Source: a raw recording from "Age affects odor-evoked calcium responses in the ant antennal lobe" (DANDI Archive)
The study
The authors use calcium imaging in living clonal raider ants (Ooceraea biroi) to ask whether odour coding in the antennal lobe differs between young, nurse-like workers (about two weeks old) and older, forager-like workers (about two months old). Ants received five general odorants or two alarm pheromones at 3% or 48% in paraffin oil, or the solvent.

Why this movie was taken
It is one trial of that collection, not chosen for what it shows, so it may be uneventful. A 61-day-old worker (clonal line B; ie1-DsRed, ObirOrco-QF2, 15xQUAS-GCaMP6s) was given 3% 4-methyl-3-heptanol, an alarm pheromone, triggered from 2.4 to 7.4 s. GCaMP6s reports calcium in Orco-positive olfactory sensory axons in the glomeruli. Right antennal lobe; up is lateral, right anterior (the picture may be rotated or mirrored). Two-photon, 40 volumes 1.21 s apart, 0 to 47.18 s; 0.385 µm pixels. Top: mean of 4 planes 25-70 µm deep; bottom: 85-130 µm. Left: fluorescence, contrast set per row. Right: dF/F against the first 3 volumes (dark grey none, brighter a rise, black a fall). Other depths are missed; averaging can blur glomeruli. Planes are aligned in x and y only: depth shifts can cause flicker or mottling, bleaching slow dimming.

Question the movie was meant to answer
Does calcium in the imaged glomeruli change around the odour stimulus, and if so where, when and for how long?

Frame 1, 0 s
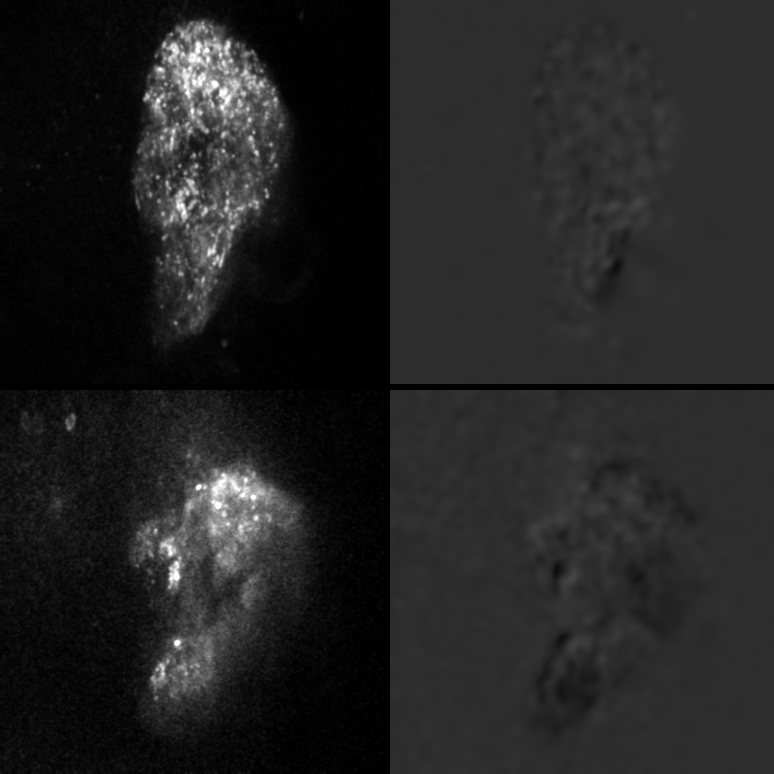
The antennal lobe is the ant's first olfactory relay. Sensory neurons in the antenna, most expressing one odorant receptor together with the co-receptor Orco, send axons here, and axons sharing a receptor generally converge on one glomerulus. Clonal raider ants have roughly 500 glomeruli. An odour that opens receptor channels drives spikes into these terminals, where calcium enters and GCaMP6s brightens, so the map of rises reports which receptor types were engaged. The trial asks which glomeruli of an older, forager-age worker respond to a low dose of 4-methyl-3-heptanol; earlier work in this species found alarm pheromones to activate only a few.

The lobe is now at rest, 2.4 s before the odour trigger. Resting GCaMP6s fills the superficial axon terminals as a dense, granular mass narrowing at one end, while deeper down it labels separate clusters around dimmer neuropil. This uneven brightness probably reflects reporter content and axon density as well as resting calcium, so it does not by itself mark active glomeruli. No glomerulus stands out above baseline. The dark patches in the narrow superficial end and deep cluster mean only slightly less signal than the baseline average, to which this volume belongs, and could come from small depth shifts.

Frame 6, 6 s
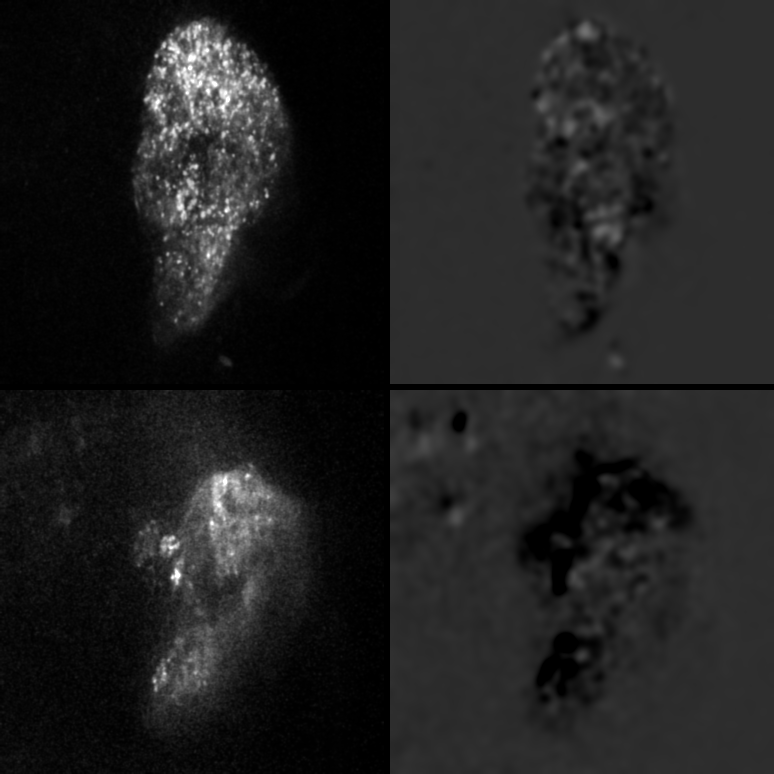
The brain has probably shifted in depth, about 3.6 s after the odour trigger, so the sudden darkening of the deep lobe is not good evidence that its axons lost calcium. Up to 5 s the deep clusters stayed near baseline. Then, within one volume, the upper cluster, side cluster and narrow-end cluster dropped together, their texture changed, and a small ring-shaped object outside the lobe vanished. Odour-evoked inhibition would not remove that object or redraw the terminals. Muscle contraction or gut movement could push the brain this way; whether the pheromone provoked it cannot be told from one trial.

Along one edge of the superficial narrow end, a streak brightened at 4 s, weakened at 5 s and was gone by 6 s. Its timing fits a brief odour response, but that edge already flickered before the odour, so movement is equally plausible. No compact glomerulus shows a convincing, sustained rise, though the shift could now hide a weak one.

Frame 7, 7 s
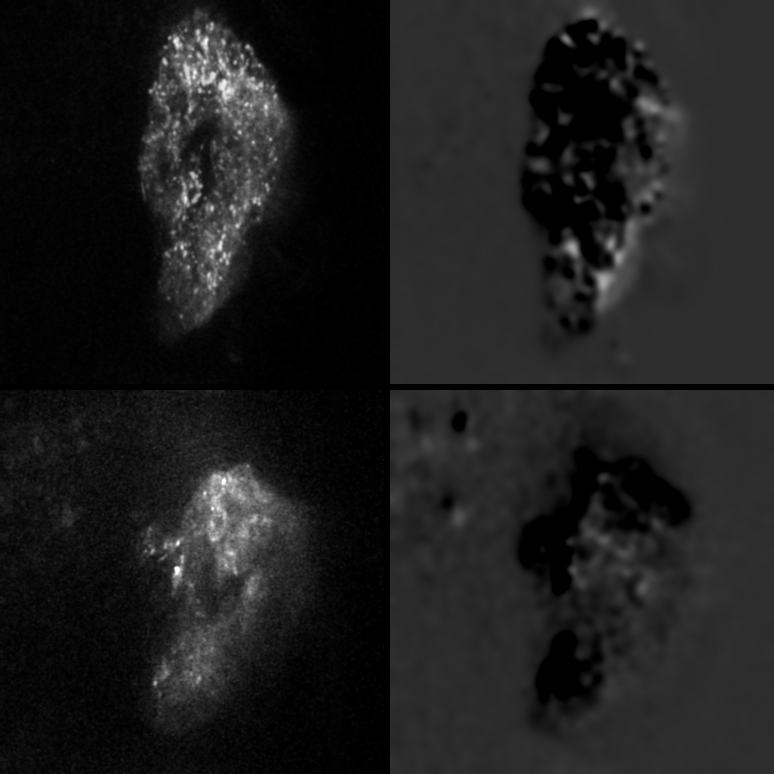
The brain displacement now dominates the superficial lobe too, so its broad darkening probably reflects different tissue in the imaging planes rather than thousands of axons losing calcium together. Within one volume, the granular terminals over most of the lobe dimmed, an elongated axon-poor core opened up, and a small object beyond the narrow end almost disappeared. The planes may now cut deeper, through a shell of terminals around sparsely labelled neuropil. The deep side cluster also lost more of its terminals. If superficial planes are scanned first, a shift beginning mid-volume would explain why the deep lobe changed first.

The odour is still on, and the edge of the narrow end that streaked at 4 s is bright again. However, this rise forms a smooth band reaching past the resting outline and continues patchily up the same side, as expected if tissue moved into view. That weakens the earlier odour interpretation, although a response hidden within the band remains possible.

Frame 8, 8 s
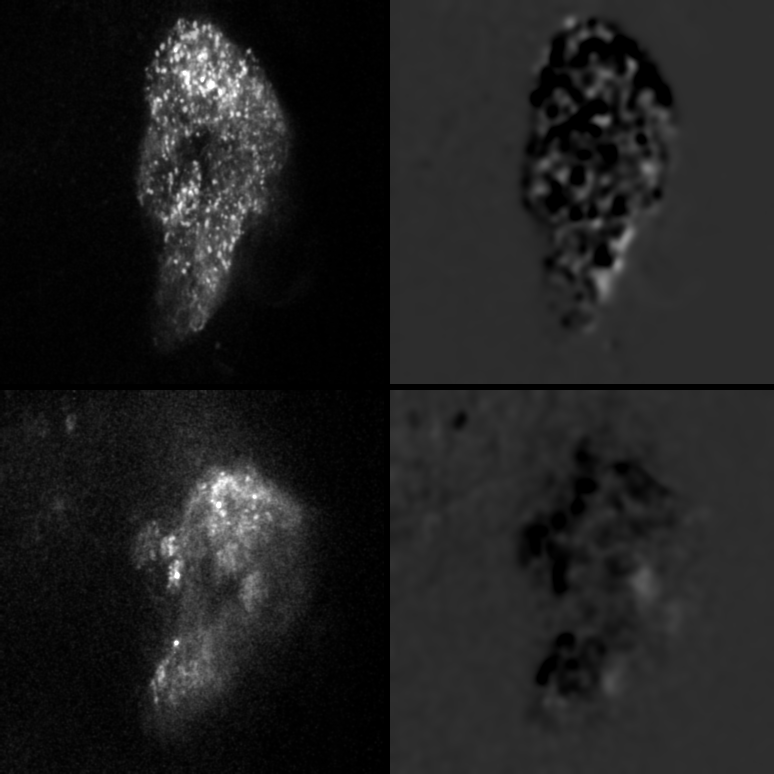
The brain is probably sliding back toward its resting depth, about 1 s after the odour trigger ended. Within one volume, the superficial terminals regained much of their granular brightness and the axon-poor core shrank. The deep side cluster reassembled, and the small object outside the deep lobe partly reappeared. Axons recovering from inhibition would not bring that object back, so its return supports displacement as the cause of the earlier darkening. Recovery is incomplete: the upper lobe, side cluster and deep narrow end remain below baseline.

The superficial narrow-end edge is still raised, but its smooth outer band has gone, consistent with displaced tissue leaving the planes. Two compact patches of deep axons now stand about 20% above baseline while the terminals around them are still below it: one opposite the side cluster, faintly raised at 7 s, and a new one on the same flank of the deep narrow end. They could be two glomeruli responding slowly to the pheromone, or tissue still shifted into view; whether they persist once the brain settles should help separate these.

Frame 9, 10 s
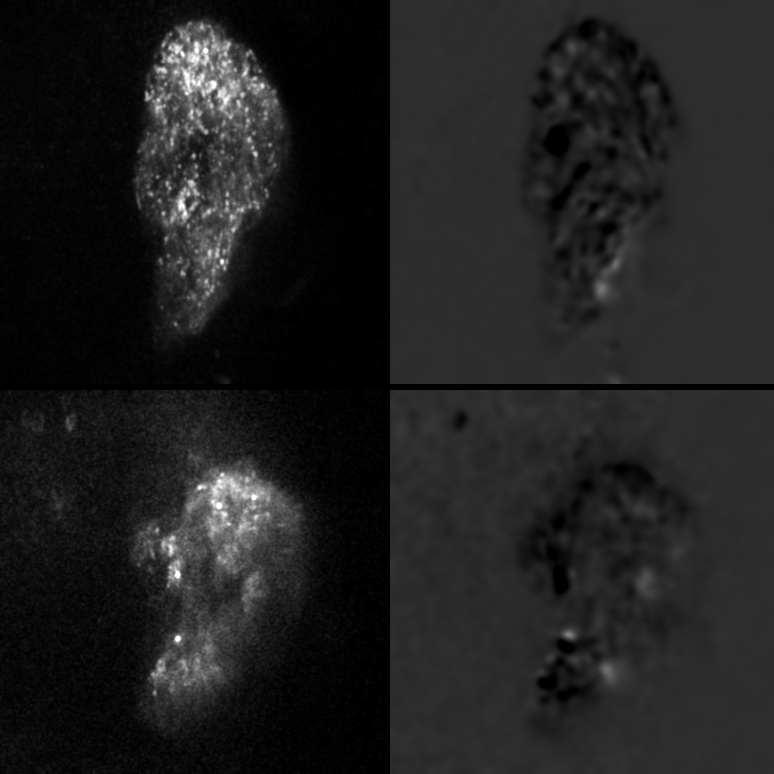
The brain has nearly returned to its resting depth, about 2.3 s after the odour trigger ended, so the remaining local rises can be judged more easily. Superficial terminals regained most of their granular brightness, leaving only a round and a slit-like deficit, and the ring-shaped object outside the deep lobe stays visible but dim. In the deep narrow end, a bright point now has a rise beside a fall, the signature of a small positional offset rather than changed calcium.

The superficial narrow-end edge has shrunk from a streak to a compact spot. At almost the same lateral position in the deep planes, the second compact patch has strengthened to about 50% above baseline, the largest rise in the deep lobe, while the terminals around it stay slightly below baseline. One glomerulus spanning both depth ranges, still carrying raised calcium, could explain this, although a remaining offset along that edge could add to it. The deep patch opposite the side cluster persists, weaker. Displaced tissue should fade as the brain realigns, so a patch that grows during realignment is more likely a slow response to the pheromone, though not yet an established one.

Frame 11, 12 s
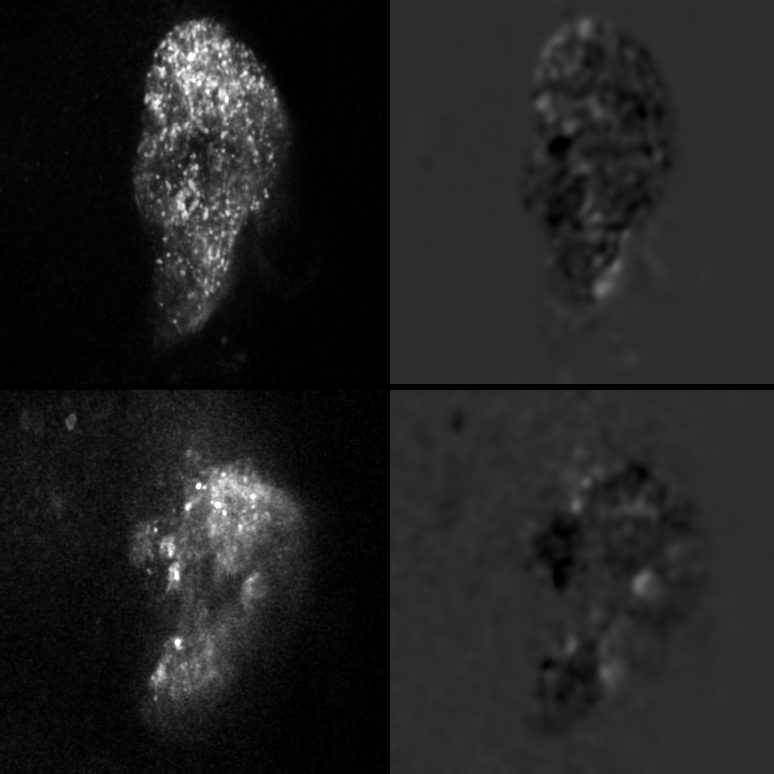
The brain has nearly settled about 4.7 s after the odour trigger ended, and two deep, glomerulus-like patches still carry raised signal. Superficial terminals are now closer to baseline than at any time since the displacement. Small movements remain: the superficial narrow-end edge almost lost its rise at 11 s, then brightened again as a faint curved structure appeared outside the lobe and terminals near the broad end rose slightly. Axon calcium would not bring outside tissue into view, so displacement probably explains most of the edge signal. The deep narrow-end patch dipped only slightly as the edge returned and remains about 40% above baseline, so it does not simply exchange signal with the edge.

The deep patch opposite the side cluster is now compact and about 30% above baseline, having doubled in one volume. Receptor neurons that keep firing while odour lingers could produce a rise that continues this long after the trigger. New bright points along the upper deep rim and a still-dim side cluster show that these planes remain slightly offset, so the patch may also be better centred in them.

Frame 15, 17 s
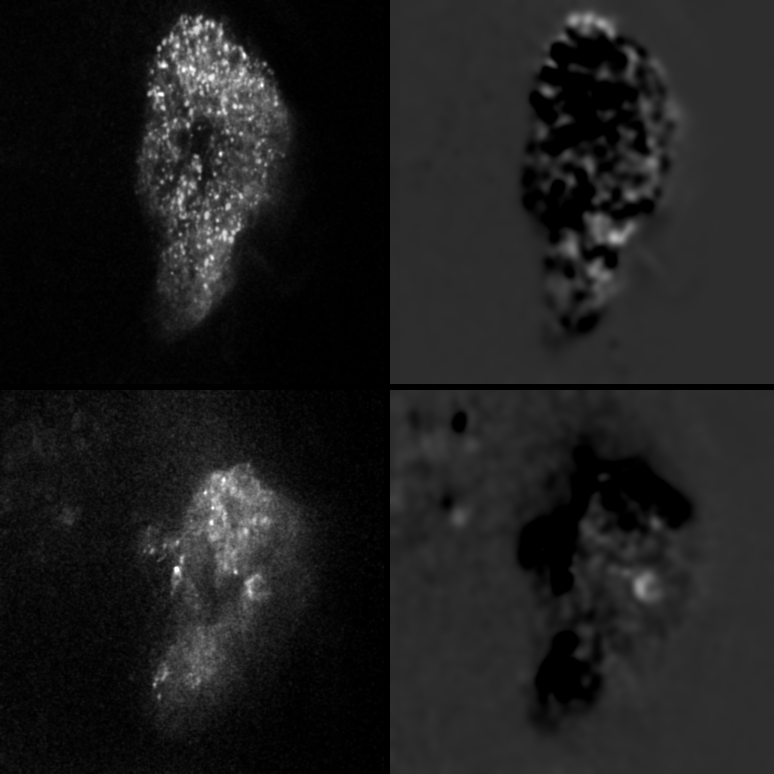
Two deep, glomerulus-like patches reached their strongest signal while the brain held nearly still, about 7 s after the odour trigger ended. By 15 s the patch opposite the side cluster and the one in the deep narrow end each stood about 60% above baseline, while terminals around them stayed near it. Growth with so little movement fits a slow pheromone response better than displacement. Other recordings agree: a second trial of this ant with the same odour brightened a compact patch at matching sites, and two other ants did so opposite the side cluster, but ethylpyrazine did not in this ant.

At 17 s, about 9.5 s after the trigger ended, the brain jumped again within one volume. Much of the upper lobe, side cluster and deep narrow end dropped, the superficial axon-poor core reopened, and the ring-shaped object outside the deep lobe vanished. Recurrence this late suggests body movement not tied to odour onset, although delayed arousal cannot be excluded. The deep narrow-end patch disappeared, as expected if a responding glomerulus left the planes. The patch opposite the side cluster stayed near 50%, its terminals forming a bright crescent around a dimmer centre. In many insects, sensory axons concentrate in a glomerulus's outer layer, so the planes may be cutting one glomerulus differently.

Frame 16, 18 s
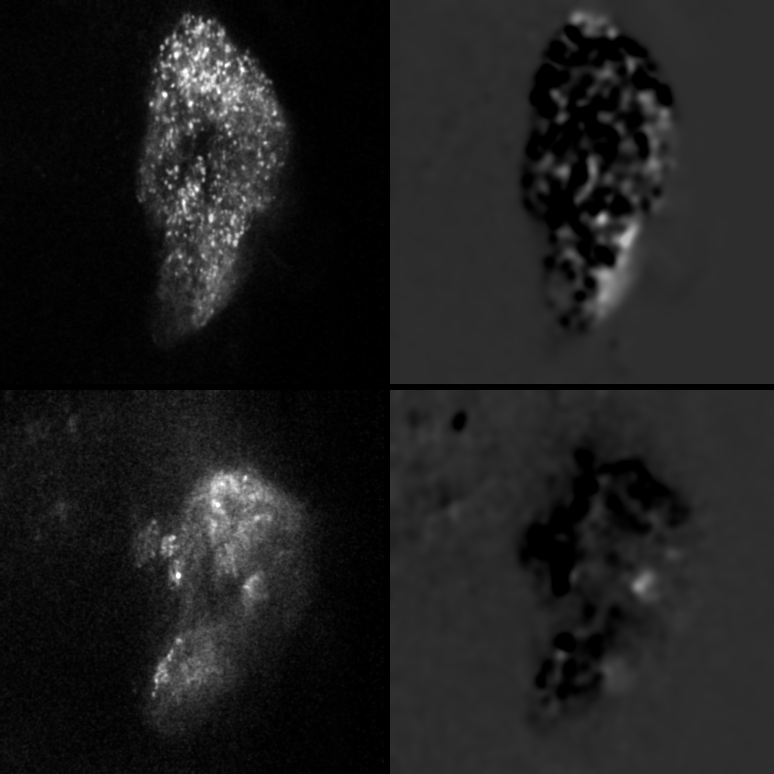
The brain has begun to slide back after its second jump, about 10.7 s after the odour trigger ended, and it repeats the sequence of the first. As at 7 s, the volume after the jump shows a smooth band of raised signal along the superficial narrow-end edge, while the axon-poor core stays open. The deep narrow end and upper lobe recover partly and the side cluster regains some terminals, and the ring-shaped object is only just visible.

Because the edge band returns with movement and no odour trigger, it is probably tissue slipping into the planes. The deep narrow-end patch behaves differently: it was lost in the jump and is coming back, about 20% above baseline, as the deep planes realign. A rise seen at rest and lost during displacement fits raised calcium in a glomerulus that moved out of view.

The deep patch opposite the side cluster has lost its crescent and become compact again, slightly weaker. That one-volume reshaping fits terminals of a single glomerulus being cut at a different depth. Its rise of more than 40% at both positions, while neighbouring axons changed greatly, favours raised calcium, although its exact size depends on where the planes cut it.

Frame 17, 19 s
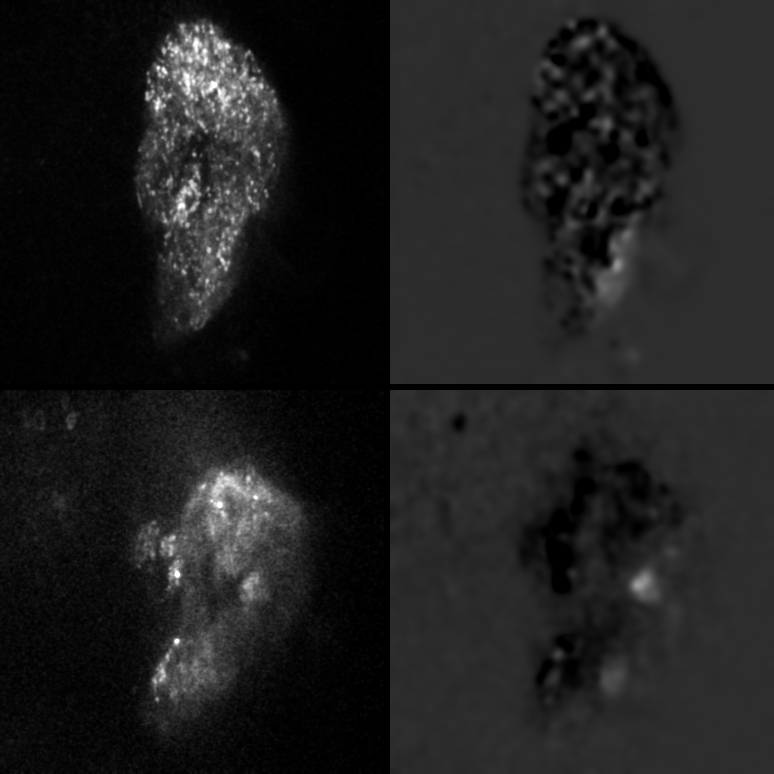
The brain is continuing its return toward resting depth, about 12 s after the odour trigger ended, and again follows the course of its first recovery. Within one volume, the superficial terminals regained much of their granular signal, the axon-poor core narrowed, and the upper deep lobe recovered partly. The ring-shaped object outside the deep lobe and a small object beyond the superficial narrow end both came back into view, which axon calcium could not cause.

The superficial edge band has weakened and shortened, as expected of displaced tissue leaving the planes. The deep patch at nearly the same lateral position strengthened to about 30% above baseline as its neighbours realigned, so it is probably a still-active glomerulus re-entering the planes rather than tissue passing from one depth range to the other.

The deep patch opposite the side cluster stays compact and has returned to about 50%. Its terminals probably still hold raised calcium, with a small local offset shown by the dim side cluster.

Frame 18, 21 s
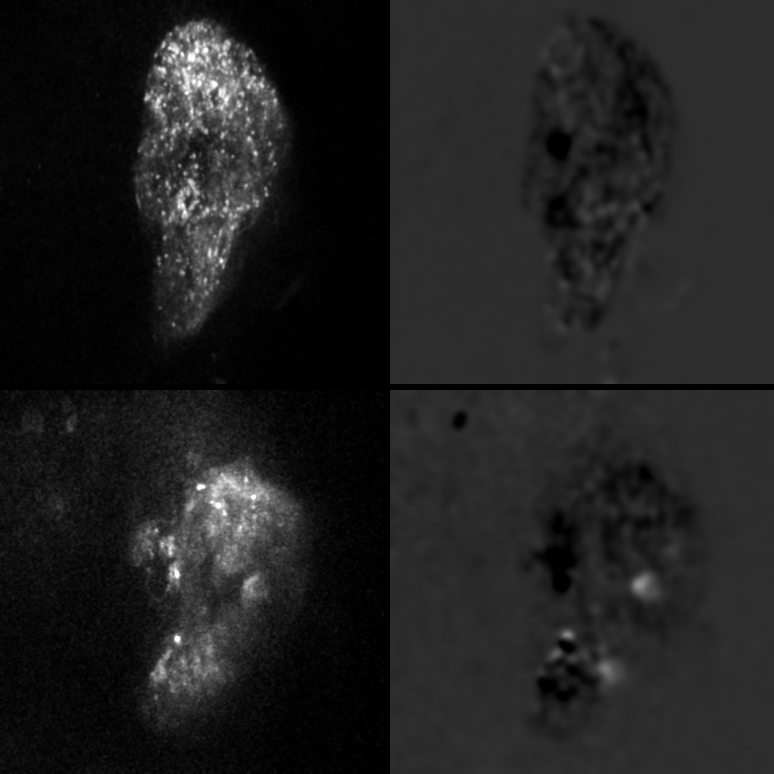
The brain has now brought its superficial terminals almost back to resting position, about 13 s after the odour trigger ended, and the narrow-end edge band has vanished within one volume. Granular signal has returned over most of the lobe and the axon-poor core has largely closed, leaving a round deficit like the one at 10 s. Losing the band exactly as the terminals realign supports displaced tissue, not axon calcium, as its source. The faint curved structure outside the lobe, seen at 12 s, is back.

The deep lobe has not realigned equally. Its side cluster is still dim, and its narrow end has become a mosaic of small falls beside a bright point, so these terminals probably sit at an offset. The compact patch on the flank of the deep narrow end has nonetheless regained nearly its strength before the jump, about 55% above baseline, without the superficial band, so the two are not simply exchanging signal.

The patch opposite the side cluster is still raised by more than 40%, and its terminals again form a crescent, which is thus not unique to the 17 s jump. Both patches stay bright as the brain realigns, so a prolonged pheromone response is likelier than a lasting offset. GCaMP6s decay alone would be over within seconds, so odour may be lingering or the receptor neurons may keep firing.

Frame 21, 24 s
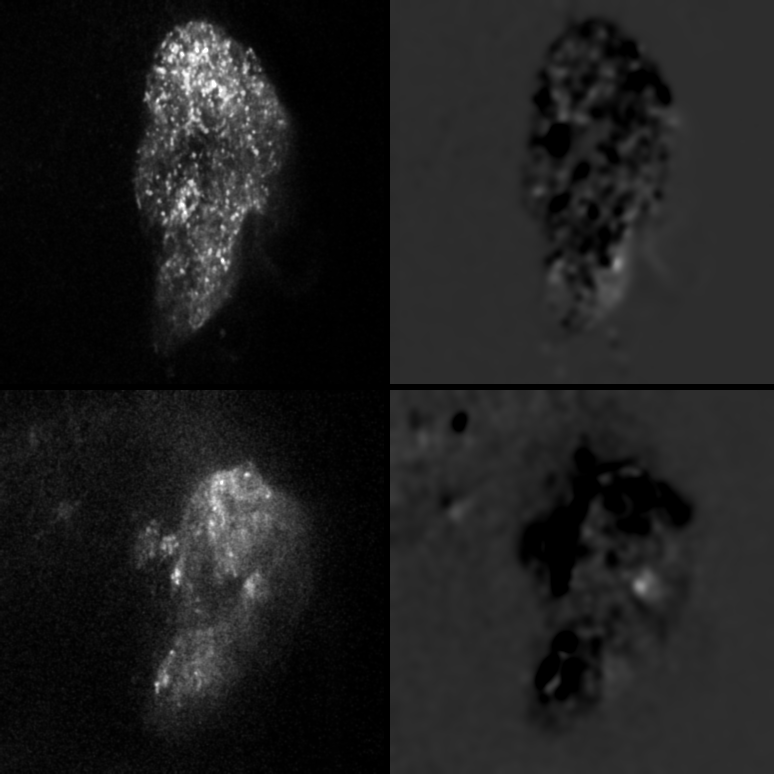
The brain lurched a third time, about 17 s after the odour trigger ended, after deep axons had come close to baseline at 22 to 23 s. Within one volume, upper-lobe, side-cluster and deep narrow-end terminals dropped sharply, superficial terminals broke into a coarse mosaic of falls, and the ring-shaped object outside the deep lobe vanished again. These lurches, roughly 11 and then 7 s apart, look like intermittent body or gut movement rather than a pheromone response, although lasting arousal remains possible.

The superficial narrow-end edge brightened at 22 s, faded at 23 s and is now strongly raised beside the mosaic, fitting tissue entering and leaving the planes. The deep patch at nearly the same lateral position, still about 45% above baseline at 23 s, has dropped to about 15%, as it did in the previous lurch, probably because that glomerulus moved partly out of the planes.

The deep patch opposite the side cluster remains about 40% above baseline through the lurch, its crescent now compact. Its terminals keep this signal across several brain positions while axons elsewhere fall sharply, which favours sustained calcium over an offset.

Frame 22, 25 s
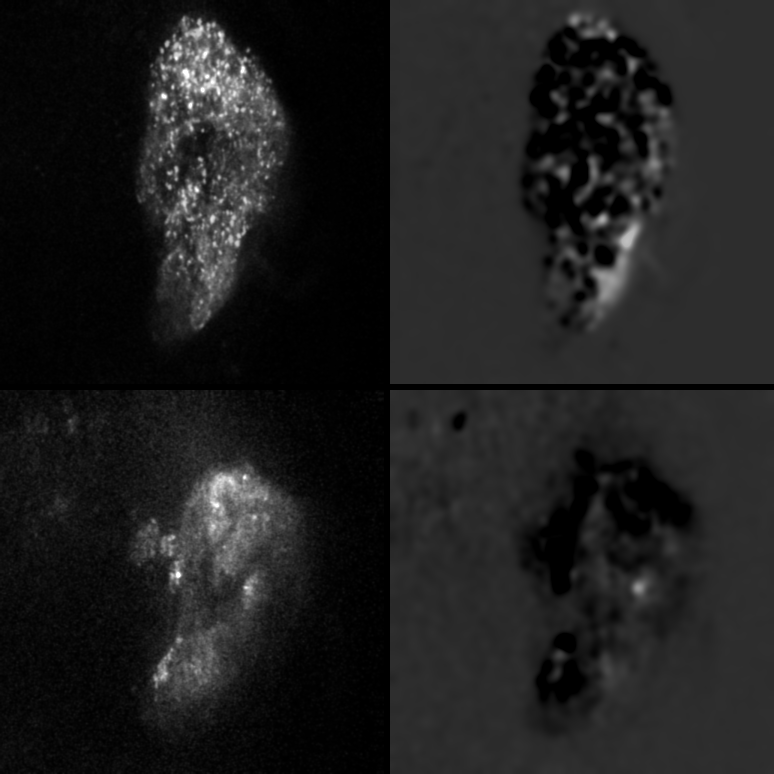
The brain is still displaced in its third lurch, about 18 s after the odour trigger ended, and superficial terminals now show the fuller effect. Their axon-poor core has reopened within one volume and falls have merged across most of the lobe, while the narrow-end edge has brightened into a long smooth band. The band followed the deep drop by one volume, as at 7 and 18 s. This third repeat, the last two without an odour trigger, makes tissue slipping into the planes the best explanation for the band, and so weakens the 4 s streak as a response. A new rim of signal at the broad tip, just beyond the resting outline, also fits a shifted cross-section.

Deep axons have only begun to recover: the upper lobe, side cluster and narrow end are still low but regained a little signal, and the ring-shaped object is faintly visible again. The patch opposite the side cluster has shrunk and weakened to about 30% but persists. Its terminals probably still hold raised calcium, yet its shape keeps changing as the brain moves, so its strength cannot be read as calcium alone.

